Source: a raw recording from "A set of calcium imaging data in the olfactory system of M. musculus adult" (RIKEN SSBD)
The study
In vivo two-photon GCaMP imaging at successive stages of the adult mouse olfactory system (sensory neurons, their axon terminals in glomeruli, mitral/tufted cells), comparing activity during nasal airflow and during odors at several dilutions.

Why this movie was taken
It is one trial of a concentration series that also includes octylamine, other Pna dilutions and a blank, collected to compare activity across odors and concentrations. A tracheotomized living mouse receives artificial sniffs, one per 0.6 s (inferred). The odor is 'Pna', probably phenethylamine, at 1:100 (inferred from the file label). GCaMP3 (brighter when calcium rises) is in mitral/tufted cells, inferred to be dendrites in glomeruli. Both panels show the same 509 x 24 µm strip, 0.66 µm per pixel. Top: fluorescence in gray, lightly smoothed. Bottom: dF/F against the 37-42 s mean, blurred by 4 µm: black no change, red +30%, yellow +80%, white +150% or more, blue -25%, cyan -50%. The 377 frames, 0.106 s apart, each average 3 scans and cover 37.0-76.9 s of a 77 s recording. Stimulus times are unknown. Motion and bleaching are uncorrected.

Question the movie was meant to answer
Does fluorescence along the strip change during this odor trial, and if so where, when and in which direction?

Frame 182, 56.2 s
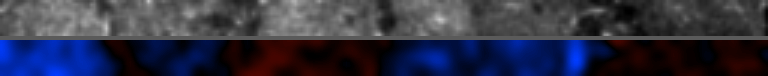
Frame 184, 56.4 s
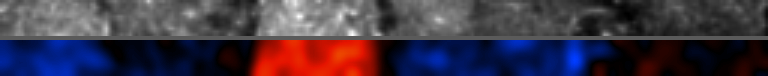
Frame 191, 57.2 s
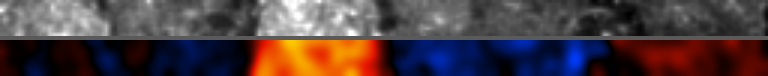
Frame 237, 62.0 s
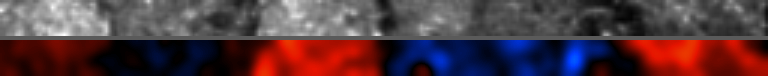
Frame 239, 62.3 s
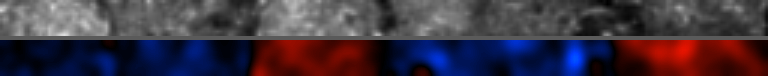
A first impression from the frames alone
Odor lowers a stretch to its no-airflow level and erases its sniff rhythm. During the odor period the tufts hold about 8% below average and the thin process about 20% below, without a 0.6 s rhythm, while the glomeruli on either side still follow airflow. The same levels and the same lack of rhythm return after 71.5 s, when airflow has probably stopped. The rhythm comes back from 62.5 s in between. The match suggests that odor removes nearly the whole airflow-driven component but not what lies beneath it, a floor set by lost drive rather than graded inhibition. Odor could act as an antagonist or inhibitor of mechanically sensitive sensory neurons, or local interneurons could gate their terminals.

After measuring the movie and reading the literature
Odor silences airflow rhythm near the no-airflow level
In one strip of one mouse's olfactory bulb, two of four odor trials removed nearly all of the activity that each puff of air drives in one stretch of output-neuron dendrites, leaving them about as dim and steady as after the puffs seem to stop, while another unit in the same strip kept pulsing.

The decisive tests cannot be run on these files: airflow was not stopped during odor, and sensory terminals were not imaged in this stretch. What follows establishes a suppression, not its cause.

Puffs of air through the nose make several glomeruli in this strip flicker without odor. In the right-centre stretch, mitral/tufted dendrites pulsed with 5.1% amplitude before Pna 1:100, 0.36% during it and 4.2% afterwards. Injected test rhythms put the residue below about 0.7%. Averaging did not create the loss: of 45 small tiles, 100% were rhythmic before odor, 0% during and 89% after, while 21 of 21 tiles in the left glomerulus stayed rhythmic. Brightness fell 13-16% in the tufts and about 42% in the process.

Near 71 s the rhythm vanished in the sniff-following regions, presumably because airflow stopped. The stretch then sat 0.3±0.4 points from its odor level, but single tufts differed by 1-2 points in either direction, and correcting for drift would put the odor level 3.3 points below the floor. The match is good to 3-4 points in about 15, not exact.

Near-complete loss occurred in 2 of 4 odor trials, all in one strip of one mouse. Octylamine 1:900 did it while exciting a different visible glomerulus, though it left a small 0.69% rhythm and a process 6.4 points above its later level. Pna 1:2700 and 1:8100 suppressed partly and out of dose order. The blank lost about a third of its airflow-driven mean over the same seconds, so valve switching or carry-over contributes.

The mechanism is open. In the tufts mean and amplitude shrink together at weak doses, which suits reduced drive; the process and the blank do not follow this rule. Loss within one sniff, while the middle glomerulus is still rising, argues mildly against inhibition from it. The possible undershoot argues the other way, and silent dendrites hide further inhibition. I rate sensory-neuron inhibition and interglomerular inhibition equally, 40% each. The reader's choice of lost drive over inhibition goes beyond the data, and the middle glomerulus's large pulses are odor responses, not airflow following.

The nearest paper opened, PMC6597857, describes odor suppression of mitral/tufted cells under artificial inhalation. What remains new is the within-trial comparison with a no-airflow floor, which was not found in the passages read. The probable source, Iwata 2017, could not be opened and may already plot these trials. This is a clear new example of a known kind of suppression.

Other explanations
1. Strong interglomerular inhibition silencing M/T cells, 0.40. For: odor suppression of M/T glomeruli is known (PMC6597857, PMC11908152); same floor because calcium rectifies; possible 3-point undershoot. Against: loss within one sniff while the middle glomerulus is only partly up; glomeruli outside the strip could be earlier. Not excluded. 'Lost drive rather than graded inhibition' is not established, and 2 of 4 odor trials are graded.
2. Presynaptic gating of sensory terminals, 0.15. Indistinguishable here.
3. Airflow failed during odor. Against: left glomerulus rhythm 6.4%, 100% of its tiles. Excluded as the whole cause.
4. Valve switch, solvent, humidity or carry-over. For: the blank dips about 9% in the same stretch from 55.4 to 61.4 s, and a sniff is disturbed near 56 s in several regions. Explains part of the drop and perhaps much of that at 1:2700, which retains about as much mean as the blank in one tuft (0.64 against 0.66). Does not explain 0 of 45 rhythmic tiles.
5. Motion, focus, bleaching, display, averaging. Shifts <=0.2 pixel; rhythm returns; tile test excludes spatial cancellation; each frame averages 3 scans at 0.106 s, which still resolves 0.6 s and shows it elsewhere. Drift and unknown detector offset limit the level comparison.
6. Light from the bright middle glomerulus would raise the stretch; it may explain the left tuft's +1.9 points.

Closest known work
Nearest opened: PMC6597857 (passages): artificial inhalation with GCaMP6f in M/T cells; cites about a third of M/T cells with odor suppression of ongoing activity and finds inhalation-linked suppression rare at 0.25 Hz. Same: odor suppression under artificial inhalation. Left as new: the comparison of level and rhythm with a no-airflow period in the same trial, not found in the passages read.
PMC11908152 (passages): suppressed and non-monotonic M/T glomeruli across concentrations, modelled by intra- and interglomerular inhibition. Differs: no rhythm or floor test in the passages read.
PMC13116878 (passages): basal glomerular activity depends on airflow; nose plugging lowers it; cites Iwata 2017 for airflow responses. Differs: no odor erasure in the passages read.
PMC7335155 (passages): antagonism between odors in sensory neurons; cites Inagaki 2020 (inhibition in sensory neurons in vivo) and Pfister 2020, neither opened.
PMC7378796 (passages): sniff-locking and inhibitory odor responses in M/T cells. PMC7444332 not open.

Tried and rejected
Not supported as sole causes: airflow failure, motion, saturation, repeated frames, spatial cancellation, frequency doubling. Registration failed during octylamine (spurious 37-pixel shift when the dim end brightened) and was ignored there. Exponential fits were usable only for Pna 1:100 and some airflow-off falls. Clean dose dependence was looked for and not found. The drift correction is invalid for octylamine (-9.0) because the stretch had not recovered by 64-70 s. File 8 was not available. A role of the visible excited glomeruli gained no support, since Pna and octylamine excite different ones most strongly.

